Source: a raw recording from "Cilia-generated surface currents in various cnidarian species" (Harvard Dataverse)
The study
The authors filmed live cnidarians of many groups (corals, anemones, octocorals, jellyfish and others) after applying a concentrated suspension of fluorescent beads, to trace any water movement along the body surface and study currents made by cilia.

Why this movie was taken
It is one recording of a survey across species, usually with three specimens or colonies each; no treatments or controls are recorded. It shows Sinularia sp., colony #3, a soft octocoral (a fleshy colony of eight-tentacled polyps), with 63-75 µm beads. It is magnified colour video under red fluorescence lighting. Beads are bright dots or clumps, and discs when out of focus; glow makes them look larger than they are. Cilia are not labelled and no tissue stain is recorded. The round black border is the edge of the optics. The colony's orientation, the scale and the time of bead application are unknown. The 300 frames are 0.1668 s apart, covering 73.0 to 122.9 s of a 194 s video (one frame in 5 kept; excerpt chosen for a steady view; dark margins cropped). Beads can also move by sinking, leftover flow or the animal's own movements, and can stick in mucus; whole-view shifts and focus or brightness changes can come from the camera or operator.

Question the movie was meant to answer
Do beads on or near the colony surface move, and if so where, in which direction and how consistently?

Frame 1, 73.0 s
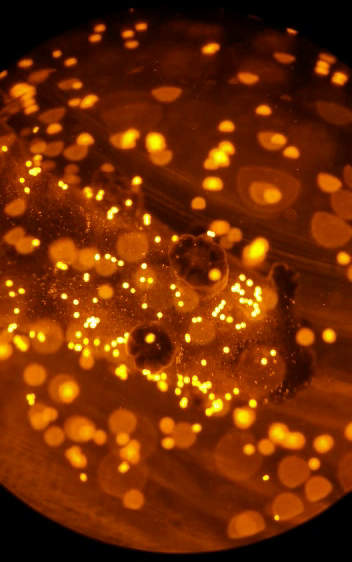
The system is a piece of Sinularia: a fleshy shared tissue, the coenenchyme, stiffened by calcareous sclerites and studded with retractable polyps whose gut cavities connect through internal canals. In octocorals generally, ciliated cells line the gut and the pharynx, where the siphonoglyph drives water inward. Whether cilia on the outer epidermis also move water along the colony, to clear sediment or renew the boundary layer, is what the beads will test. Mucus could oppose that transport by trapping them.

Here the colony surface forms the sharply focused band across the field, ending in a dark, ragged margin. Two dark discs with scalloped rims and radial folds are probably polyps seen end-on, contracted or with tentacles drawn in. They span very roughly eight to ten bead images, suggesting about half a millimetre, although glow makes this uncertain. Fine specks in the tissue might be sclerites, but attached debris is possible.

Many beads already sit in the tissue's focal plane, singly and in clusters, densest near the ragged end and along one flank. One lies over each disc, though nothing shows it has been swallowed. Broad, blurred beads lie at other depths. This patchiness could reflect settling, mucus capture or earlier currents; a single frame cannot show whether cilia are moving anything.

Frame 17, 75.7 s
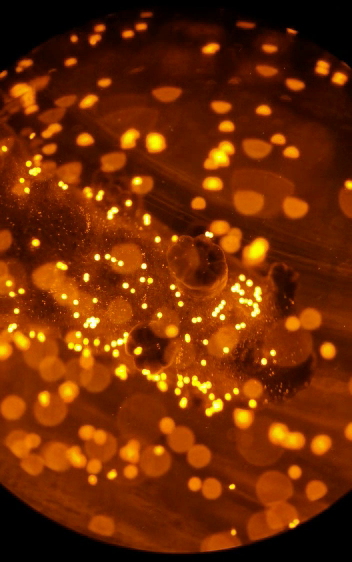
The water over the colony is moving, while the tissue and the beads held on it are still. Clusters near the ragged end and along the bead-lined flank keep their arrangement, consistent with mucus capture, weak flow at the surface or simple settling. Blurred beads slide across them without dislodging any. The bead that lay over the upper polyp was only passing: it drifted steadily away toward the bead-lined flank, at about half a polyp diameter per second. The one over the lower polyp shifted less, toward its rim, so neither shows feeding.

Many drifting beads, over the colony and beyond its flank, share this obliquely transverse course away from the ragged end. One very defocused bead over that end moves nearly opposite, so neither camera motion nor uniform sinking explains everything. Depth-dependent circulation is likely, but leftover flow could produce it as well as cilia. The upper polyp's altered interior coincides with a blurred bead crossing it, so contraction is not established.

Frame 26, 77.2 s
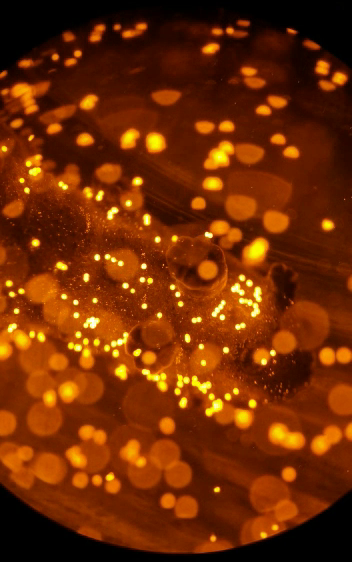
The water above the colony keeps up a sheared flow, and beads are now sinking out of it onto the tissue. Between the ragged end and the lower polyp, a small sharp bead that drifted in at nearly 0.3 upper-polyp diameters per second has slowed to well below 0.1 and almost stopped among held beads, moving none of them. Many held beads may have arrived this way; mucus need not have caught them. On the lower polyp's disc, the sharp bead, which now looks like a touching pair, has also slowed almost to rest, about a third of a diameter from where it began.

Blurred beads still pass over both polyps on parallel oblique courses at about 0.35 diameters per second, without slowing or turning in. Both polyp outlines hold, so a feeding current and contraction are not evident.

Drifting beads pass over the ragged end without moving those held there, and the largest, most defocused one still creeps the opposite way. This strengthens the case for depth-dependent circulation, which cilia, residual flow or convection could drive.

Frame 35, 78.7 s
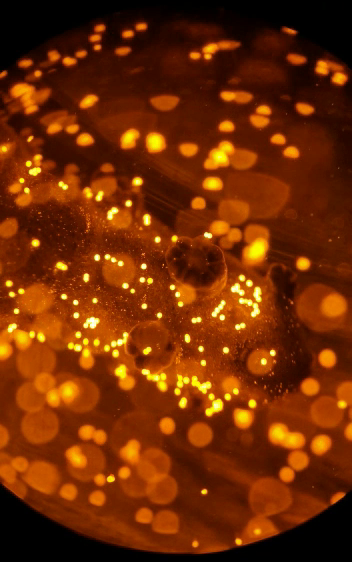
A pair of beads on the lower polyp's disc now moves on its own course. After nearly stopping toward one side of the disc, the pair turns back and travels almost 0.2 upper-polyp diameters toward the centre, at about 0.12 per second, as a blurred bead overhead leaves the other way. The polyp's outline holds, so obvious contraction is not the cause. Cilia on the exposed polyp surface could do this, as could a small eddy, a reversed layer of deep water, or sliding down a hollow disc; none is separable here, and ingestion is not shown.

Higher up, the water keeps circulating in layers. Just past the ragged end, the most defocused bead moves outward while a smaller one crosses it in nearly the opposite direction, so counterflow runs at different depths.

The bead over the upper polyp leaves across its rim without turning inward, uncovering dark sectors between pale folds. The earlier change there was therefore probably an overlying bead. Clusters on the tissue hold, but so do several beads beyond the colony, so immobility alone cannot demonstrate capture by mucus.

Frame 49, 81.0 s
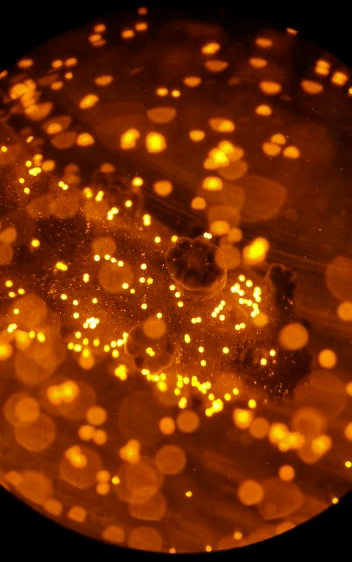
The bead pair on the lower polyp stops travelling and begins to turn over near the disc's centre. Its long axis swings through roughly 90 degrees between 78 and 80.5 s while the polyp's outline holds. Beads that turn in place are not yet firmly stuck; a local eddy, cilia or settling into a fold could turn them, and nothing shows them being swallowed.

Above, the water keeps shearing past. A blurred bead from beyond the ragged end crosses that margin and the edge of its cluster at about half an upper-polyp diameter per second, displacing none of the held beads. Another reaches the lower polyp at about a third of a diameter per second without turning to its centre, and the large bead past the ragged end continues outward against the main drift.

Beyond the bead-lined flank, one bead stops and blurs, probably on the dish floor, after creeping toward the ragged end; another sharp bead creeps the same way as others drift past. Slow reversed water thus probably lies beneath the main stream, and could also have pushed the pair on the polyp.

A passing bead uncovers a dark, lobed patch near the ragged end, possibly another retracted polyp.

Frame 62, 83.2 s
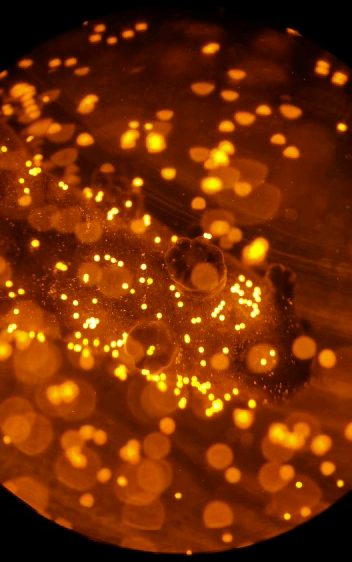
The water is circulating past the colony at several depths, and the pair on the lower polyp is still being turned beneath it. Having come to lie one way, the two beads swing back through about 100 degrees between 80.5 and 83 s without leaving the disc's centre. Passing blurred beads keep their own course, so the disturbance is local to the polyp's surface; eddy, cilia and settling remain possible.

Beside the flank opposite the bead-lined one, near the upper polyp, a strongly defocused bead moves away from the colony while a smaller one crosses the same spot toward it. The counterflow is therefore not confined to the ragged end, where the large outbound bead has left view.

Past the bead-lined flank, two sharply focused beads travel in parallel at about 0.4 upper-polyp diameters per second, while two others nearer the middle creep in opposite directions. Such speed out in open water favours residual or convective circulation, though ciliary input remains possible.

A blurred bead slides onto the upper polyp at about a quarter-diameter per second. Neither polyp visibly contracts, and beads on the possible third polyp stay put.

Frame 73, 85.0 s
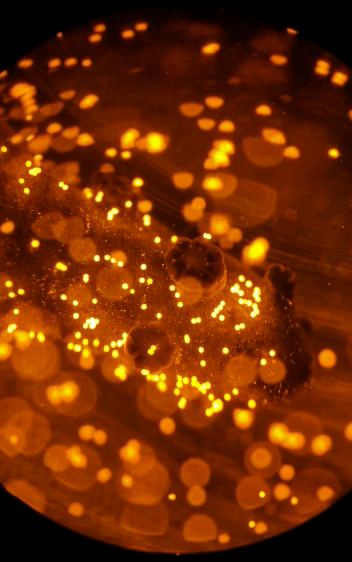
The water keeps circulating over a passive colony, and its course now appears to bend across the field. Near the flank opposite the bead-lined one, drifting beads cut almost straight across the colony's axis. Past the bead-lined flank, small sharp beads run more obliquely away from the ragged end, at similar speeds of roughly 0.35 to 0.45 upper-polyp diameters per second. A pair passing two stationary bright beads keeps its spacing. Uniform sinking cannot explain this curvature. A broad residual or convective flow, perhaps deflected by the colony, probably can, while a ciliary contribution is untested.

Counterflow also persists near the upper polyp: a strongly defocused bead moves outward while smaller ones head toward the tissue.

Both polyps hold their shape. The bead over the upper polyp reaches its rim at only about 0.2 diameters per second, and another leaves the lower polyp, whose central beads stay put. Over the ragged end, a passing bead uncovers two held beads, still in place. Neither feeding nor surface transport is evident.

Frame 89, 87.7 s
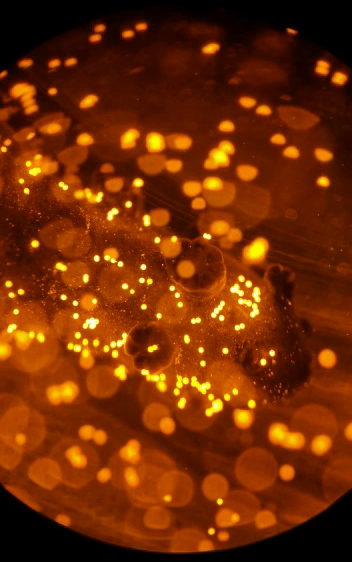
The water over Sinularia keeps a consistent course at each level while the surface below carries none of the passing beads. Two blurred beads cross the same row of held beads about 2.7 s apart, on nearly the same path and at about 0.35 upper-polyp diameters per second; the row does not shift. This repeatability suggests a persistent stream, but it cannot distinguish cilia from residual or convective circulation.

On the lower polyp, the central pair turns by a further 35 degrees or so with its centre nearly fixed, then almost stops. It is probably bedding into the disc, without sign of being swallowed.

One bead crosses the upper polyp's rim and reaches its disc at roughly 0.4 diameters per second, followed by a slower one at about 0.25. Neither is visibly drawn toward the centre, and the disc keeps its outline. At the flank beyond, a bead pair crosses onto the tissue edge without clear slowing or loss of spacing. It now overlaps held beads; adhesion would show only if it stops there.

A strongly defocused bead farther out still moves away from the colony as others approach, so the counterflow persists.

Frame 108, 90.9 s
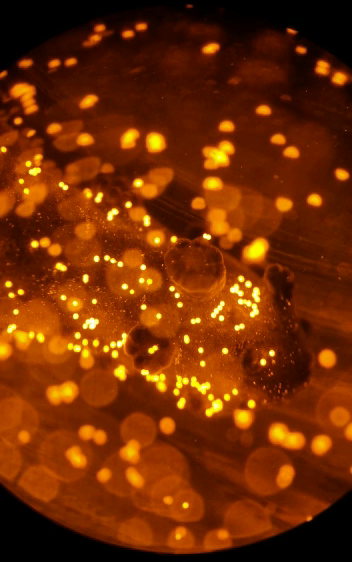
The water goes on moving over the colony without the tissue visibly capturing or carrying beads. The pair that had reached the flank is a clear test: rather than stopping on the held beads, it travels on over the coenenchyme at about 0.3 upper-polyp diameters per second, keeping nearly constant spacing. It was therefore riding above the surface, not adhering. A bead that crossed the held row also continues at similar speed, leaving the row in place.

Both beads leave the upper polyp, the second again slower, at about 0.2 diameters per second. The disc looks paler, but its rim holds, so overlying blur is as likely as polyp movement. The lower polyp's central beads stay put.

Beyond the bead-lined flank, two sharp beads slow together, from roughly 0.2 to 0.1 diameters per second. This could mean fading residual flow or entry into slower water. On the opposite side, the outward-moving bead leaves view while another heads inward, so counterflow persists without evidence of a ciliary source.

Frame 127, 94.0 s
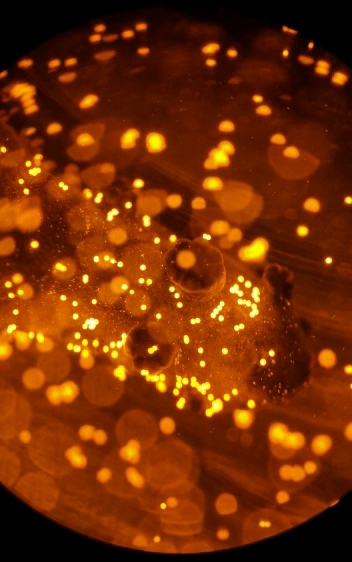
The water over Sinularia still moves as stacked streams, and the coenenchyme neither holds nor visibly conveys the passing beads. Two blurred beads that lined up with a third slide together across the tissue, away from the upper polyp, at about 0.25 upper-polyp diameters per second. The third stays exactly in place, probably resting or stuck, so the flow above it is too weak or too high to move it.

The upper polyp's dark sectors reappear as a broad blur shifts off, leaving the rim unchanged, so its earlier pallor was most likely an overlying bead. A smaller bead then crosses from the flank onto the disc at about 0.25 to 0.3 diameters per second without curving inward. Another grazes the lower polyp's rim while the central beads stay put. Neither polyp shows feeding or contraction.

Outside the upper polyp's flank, another strongly defocused bead heads outward at about 0.4 diameters per second as smaller ones approach. This recurring return stream fits residual or convective circulation, though ciliary input is not excluded.

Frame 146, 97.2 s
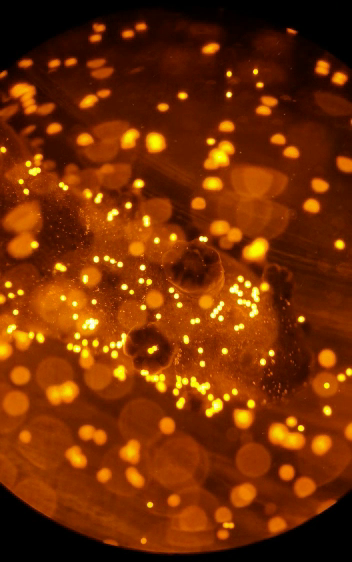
The water outside the upper polyp's flank is running as an orderly sheet, while Sinularia's surface still adds no visible transport. Four sharply focused beads travel together toward the colony at about 0.4 upper-polyp diameters per second, with only slight rearrangement. Such low shear in open water, away from the tissue, fits broad residual or convective flow better than local ciliary stirring, though ciliary input is not excluded. Strongly defocused beads move outward in the same region, one at about 0.35 diameters per second and an overlapping group at nearer 0.1, so the return stream also has layers.

The bead on the upper polyp leaves across its rim at a steady 0.25 to 0.3 diameters per second, and another skirts the far rim at similar speed. Neither curves inward, so no feeding current is evident. The lower polyp's lobed rim and dark sectors look clearer, probably because overlying blur has cleared; slight relaxation is possible. Its central beads and the held clusters stay put.

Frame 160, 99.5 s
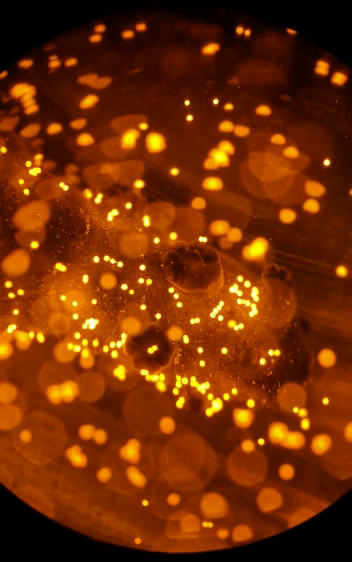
The water just above Sinularia is moving quickly, yet the coenenchyme neither catches nor carries beads. The clearest test is a bead only slightly out of focus, so probably close above the tissue. It passes through the held cluster near the ragged end at about 0.35 upper-polyp diameters per second, without visibly slowing or displacing a neighbour. The held beads are therefore probably stuck or sheltered in slower water at the surface itself.

Counterflow also runs over the tissue. A strongly defocused bead slides outward at roughly 0.2 diameters per second and partly hides the possible third polyp. Beyond the flank, three of the four sharp beads keep near 0.37, while the blurrier fourth falls behind at about 0.28, so speed probably varies with depth. Such layering still fits residual or convective circulation, with ciliary input unresolved.

The upper polyp's scalloped inner edge looks clearer; slight relaxation is possible, but passing blur could explain it. Blurred beads reach the lower polyp's rim without visible capture.

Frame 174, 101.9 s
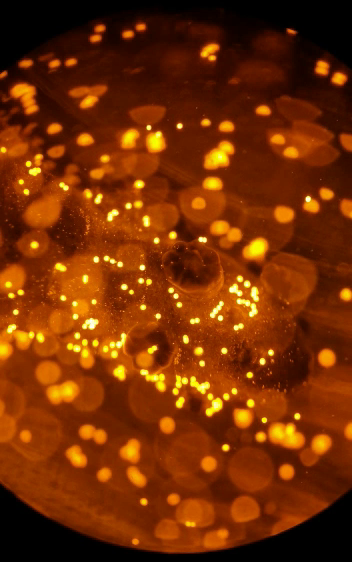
The water carries beads straight over Sinularia's lower polyp and very close to its tissue, and the colony still captures none. A blurred bead enters that polyp at its rim, passes directly over its two central beads and reaches the opposite side at about 0.28 upper-polyp diameters per second. It neither stops nor shifts the central beads, and the disc does not visibly close, so even a path over the polyp's centre shows no feeding current or tentacle response.

At the ragged end, a sharply focused bead slips between two held beads at about 0.25 diameters per second, leaving both in place. Moving water therefore reaches near the tissue's focal depth. The held beads are probably stuck, or in thin, slower water. This could be the base of the residual or convective stream; near-surface cilia might contribute, but the course matches the wider drift.

Beyond the upper polyp, the bead group slows to about 0.3 and its blurrier member to 0.2, while strongly defocused beads still head outward. This fits entry into slower water or fading flow.

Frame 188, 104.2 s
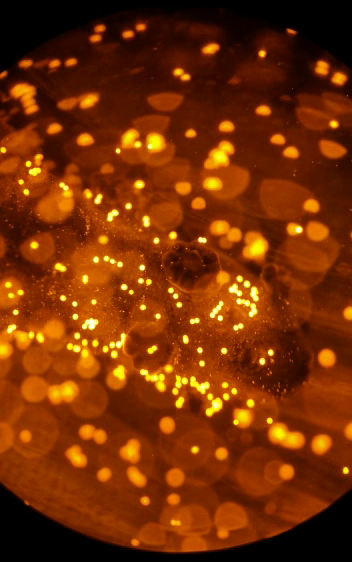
The water continues to pass Sinularia as stacked streams, and it now moves more slowly near the tissue while the coenenchyme still retains nothing. A sharply focused bead, probably the one that slipped between held beads, travels on toward the bead-lined flank at about 0.2 upper-polyp diameters per second. A sharp pair just outside that flank moves at a similar speed with its spacing unchanged. Viscous drag at a passive surface, or fading leftover flow, would explain this slowing without ciliary driving, though cilia are not excluded.

A blurred bead reaches the upper polyp's rim at roughly 0.3 diameters per second with no inward turn. The bead on the lower polyp leaves, and its central beads stay put; neither disc visibly contracts.

Over the upper polyp's flank and beyond, strongly defocused beads move outward at about 0.25 to 0.33 diameters per second, sustaining the counterflow. One uncovers a small lobed outline at the tissue edge, possibly another retracted polyp or a fold.

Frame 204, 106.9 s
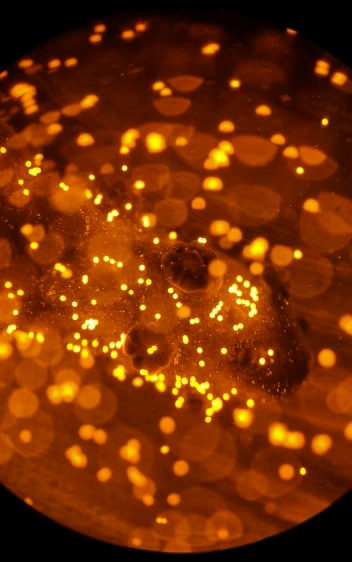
The water outside Sinularia is still running briskly. The slowing noted near the tissue therefore looks local rather than a general fading of leftover flow. Well beyond the upper polyp's flank, two sharp beads head toward the colony at about 0.38 upper-polyp diameters per second. Closer to that flank, another moves at only about 0.16 and on a steeper course toward the tissue edge. Drag or deflection by the colony would explain this; local ciliary flow is possible but unproven.

Farther from the ragged end, two sharp beads drift onto the same flank at roughly 0.25 diameters per second. They are near the tissue's focal depth, so whether they stop will test mucus capture.

A blurred bead grazes the upper polyp's rim and leaves over the coenenchyme at a steady 0.35, while another reaches the rim behind it. Neither turns inward, and both discs hold. Strongly defocused beads continue outward at nearly 0.3, so the counterflow persists above tissue whose held beads stay fixed.

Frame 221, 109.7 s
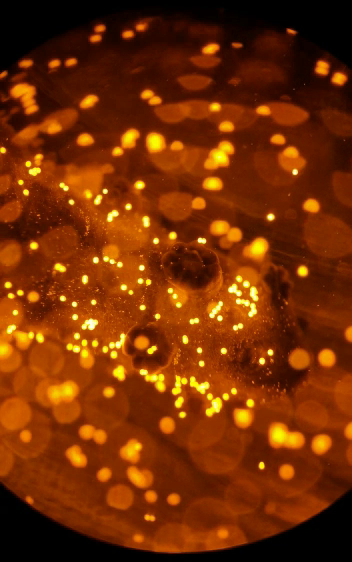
Sinularia's tissue still does not capture the beads that reach its flank, although they slow over it. The two sharp beads that had reached the tissue, farther from the ragged end, move on past held beads with their spacing unchanged. Their speed drops from about 0.25 to 0.19 upper-polyp diameters per second. Drag near a passive surface would explain this, and mucus has not stopped them so far. In open water beyond the upper polyp, the other sharp pair keeps a faster 0.35.

The slow bead beside that flank was not heading into the tissue, as I had suggested. It now creeps at about 0.1 along the edge toward the ragged end, blurring as it probably changes depth, consistent with water deflected by the colony.

Blurred beads cross the upper polyp's near rim and run onto the lower polyp's disc on nearly parallel paths at about 0.3, without visible contraction or capture. Strongly defocused beads still move outward at a similar speed, so residual or convective circulation remains sufficient, with ciliary input unresolved.

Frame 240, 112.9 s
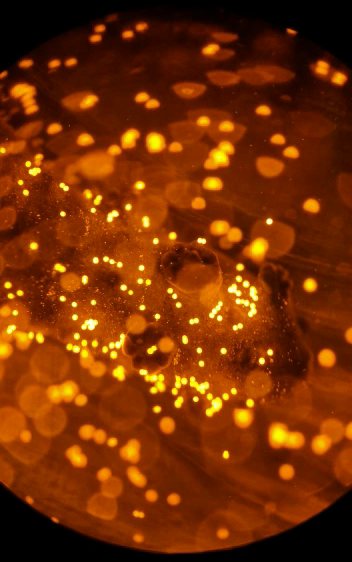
Beads are now dropping out of the slowing water, and one comes to rest on Sinularia. On the flank opposite the bead-lined one, the leader of the pair crossing held beads slows from about 0.2 to 0.03 upper-polyp diameters per second and by 112 s lies still on the coenenchyme, well clear of its neighbours. Its follower drops to about 0.1. In the open beside that flank, four more beads stop within about two seconds, at slightly different focus, probably on the dish floor. Arrest beside the colony as well as on it points to sinking into slow bottom water; mucus may help hold a bead but is not needed to stop it.

Outside the bead-lined flank, a sharp bead runs nearly parallel to the tissue edge, away from the ragged end, at about 0.15. The other sharp pair keeps its spacing at about 0.3, and its leader reaches the tissue beside the held cluster.

A broad pale disc spreads over the upper polyp while its rim holds, so this is probably a bead in the return stream, not swelling. Blurred beads reach the lower polyp's rim without turning sharply inward. Nothing yet ties the flow to cilia.

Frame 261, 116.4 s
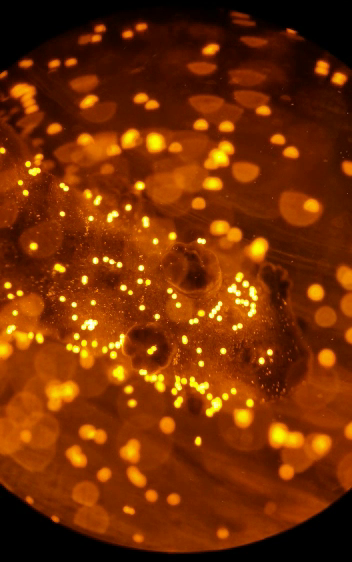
Sinularia's surface now holds a bead that has not moved on, and a second is stopping near it. On the flank opposite the bead-lined one, the bead that settled on the coenenchyme stays in place through this interval, and its former follower slows from about 0.1 to 0.03 upper-polyp diameters per second. Both probably sank into the slow layer at the tissue; mucus could be holding them, but nothing pulls on them hard enough to tell. The slow bead outside the upper polyp's flank has likewise stopped, off the tissue.

Other beads still ride above the surface. The leader of the second sharp pair passes the held cluster and continues at about 0.3, while its follower reaches the cluster at the same speed.

Along the bead-lined flank, three sharp beads creep away from the ragged end at only 0.11 to 0.15. One had drifted in from open water and slips through the held row without visibly displacing it. Drag and deflection would explain this, though cilia could contribute.

A blurred bead crosses the lower polyp's two central beads without shifting them. Dark sectors reappear in the upper polyp inside an unchanged rim, so the pale disc was an overlying bead. Strongly defocused beads still head outward.

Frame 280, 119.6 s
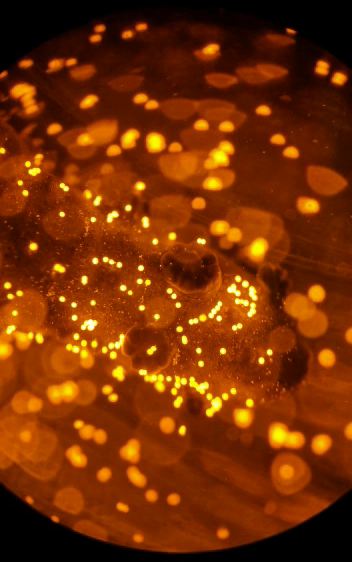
Another bead near Sinularia's surface slows sharply, much as earlier ones did before they came to rest. The leader of the second sharp pair, between the held cluster and the lower polyp, falls from about 0.25 to 0.1 upper-polyp diameters per second. Its follower keeps about 0.3 and nearly halves the gap, so the stream has not simply faded. The leader has probably sunk into the slow layer against the coenenchyme, or begun to drag in mucus.

On the flank opposite the bead-lined one, the first settled bead remains fixed. The second has almost stopped and creeps back toward the ragged end by less than half a bead image. This is too small and too isolated to show ciliary transport, and neighbouring held beads do not join it.

Beyond the upper polyp, a blurred bead heads inward at about 0.3 while a broader one passes it outward at 0.2, sustaining the counterflow. An outbound disc uncovers the upper polyp's radial folds inside an unchanged rim. Both polyps otherwise appear passive, and sharp beads past the bead-lined flank still creep at about 0.1.

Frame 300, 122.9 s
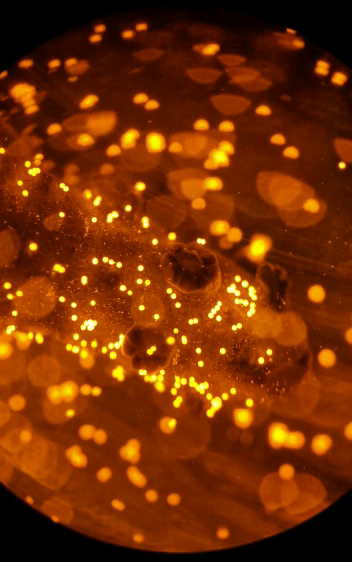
The water carries one bead past another that has settled on Sinularia's tissue. The pair's leader, between the held cluster and the lower polyp, slows through about 0.05 upper-polyp diameters per second and by about 121 s is at rest, to within the tissue's own slow creep. Its follower overtakes it at roughly 0.2 and reaches that polyp's rim. Neighbouring beads thus move at very different speeds, so a thin slow layer probably lies at the coenenchyme under faster water.

The leader joins the two beads settled earlier on the flank opposite the bead-lined one, both still in place. Landing is therefore a repeated outcome. Whether mucus then holds the beads, or they simply rest in slow water, cannot be told without a stronger flow to lift them. The polyp does not visibly contract, and whether the follower goes onto its disc is unresolved.

Beyond the upper polyp, a blurred bead heads steadily toward the colony at about 0.33 while broad defocused beads pass it outward at nearly 0.3. The layered counterflow persists to the end of the excerpt; residual or convective circulation explains it, with no demonstrated ciliary transport along the surface.

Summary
Sinularia's coenenchyme unites its retractable polyps; whether epidermal cilia stir the water outside was the open point. From 73 to 123 s both clear polyps appeared retracted. Beads drifted over them in layered streams, mostly at 0.2 to 0.4 upper-polyp diameters per second, with outward counterflow above. Many crossed held clusters without displacing them (90.9, 99.5, 101.9 s).

Beads also sank out of this flow throughout. Six came to rest on the colony: one by 77 s, a pair on the lower polyp's disc by about 90 s, two on one flank at about 112 and 116 s, and one at 121 s while its follower passed. At least fifteen more stopped beside it, probably on the dish floor. Several of these, past the bead-lined flank, first crept back toward the ragged end, so a slow reversed layer probably lies deepest.

The tissue itself crept by about half a bead image, away from the ragged end and toward the bead-lined flank, while beads on the floor stayed fixed. Slow contraction or settling is likelier than camera drift.

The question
The movie answers it partly. Beads move clearly above and beside the colony, along repeatable oblique paths (87.7 s), with opposing movement at other depths (78.7, 83.2, 97.2, 122.9 s). Beads that reach the surface slow and stop, and then mostly keep their place, apart from creep shared with the tissue. The clearest local exception is the pair on the lower polyp, which moved back toward the disc's centre against the overhead drift and turned over there (77 to 90 s). No consistent transport along the epidermis is evident. In hexacorals, epidermal cilia can make vortices about 0.2 to 0.5 mm across (PMC7200650, PMC13319206); no regular swirl of that size is evident here, but weak or smaller ciliary flow could be missed with such large beads. Counterflow and fast drift in open water fit residual or convective circulation. Without a control, ciliary transport is neither shown nor excluded.

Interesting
First, the lower polyp's bead pair slowed, reversed by about two bead images toward the centre, rocked through roughly 90 to 100 degrees each way, and then lay still. Cilia on the polyp, an eddy, the deep reversed flow, or settling into a hollow disc could do this; ingestion is not shown. I am confident of the movement, not its cause. Filming the same polyp in profile with small tracers, before and after arresting cilia, would test it.

Second, beads settled on tissue and floor alike, so a bead lying on Sinularia is weak evidence for mucus capture. Confidence in the settling is high, in adhesion low. A gentle water pulse, compared with a colony-shaped inert model, would show which beads are held.

Third, two beads at the upper polyp's outer rim shifted about two bead images over the excerpt, far more than the polyp or neighbouring held beads. They may have slipped down the rim, or the rim may have folded locally. I am fairly sure of the shift, not its cause. Tracking rim beads with and without an anaesthetic, from several angles, would test it.

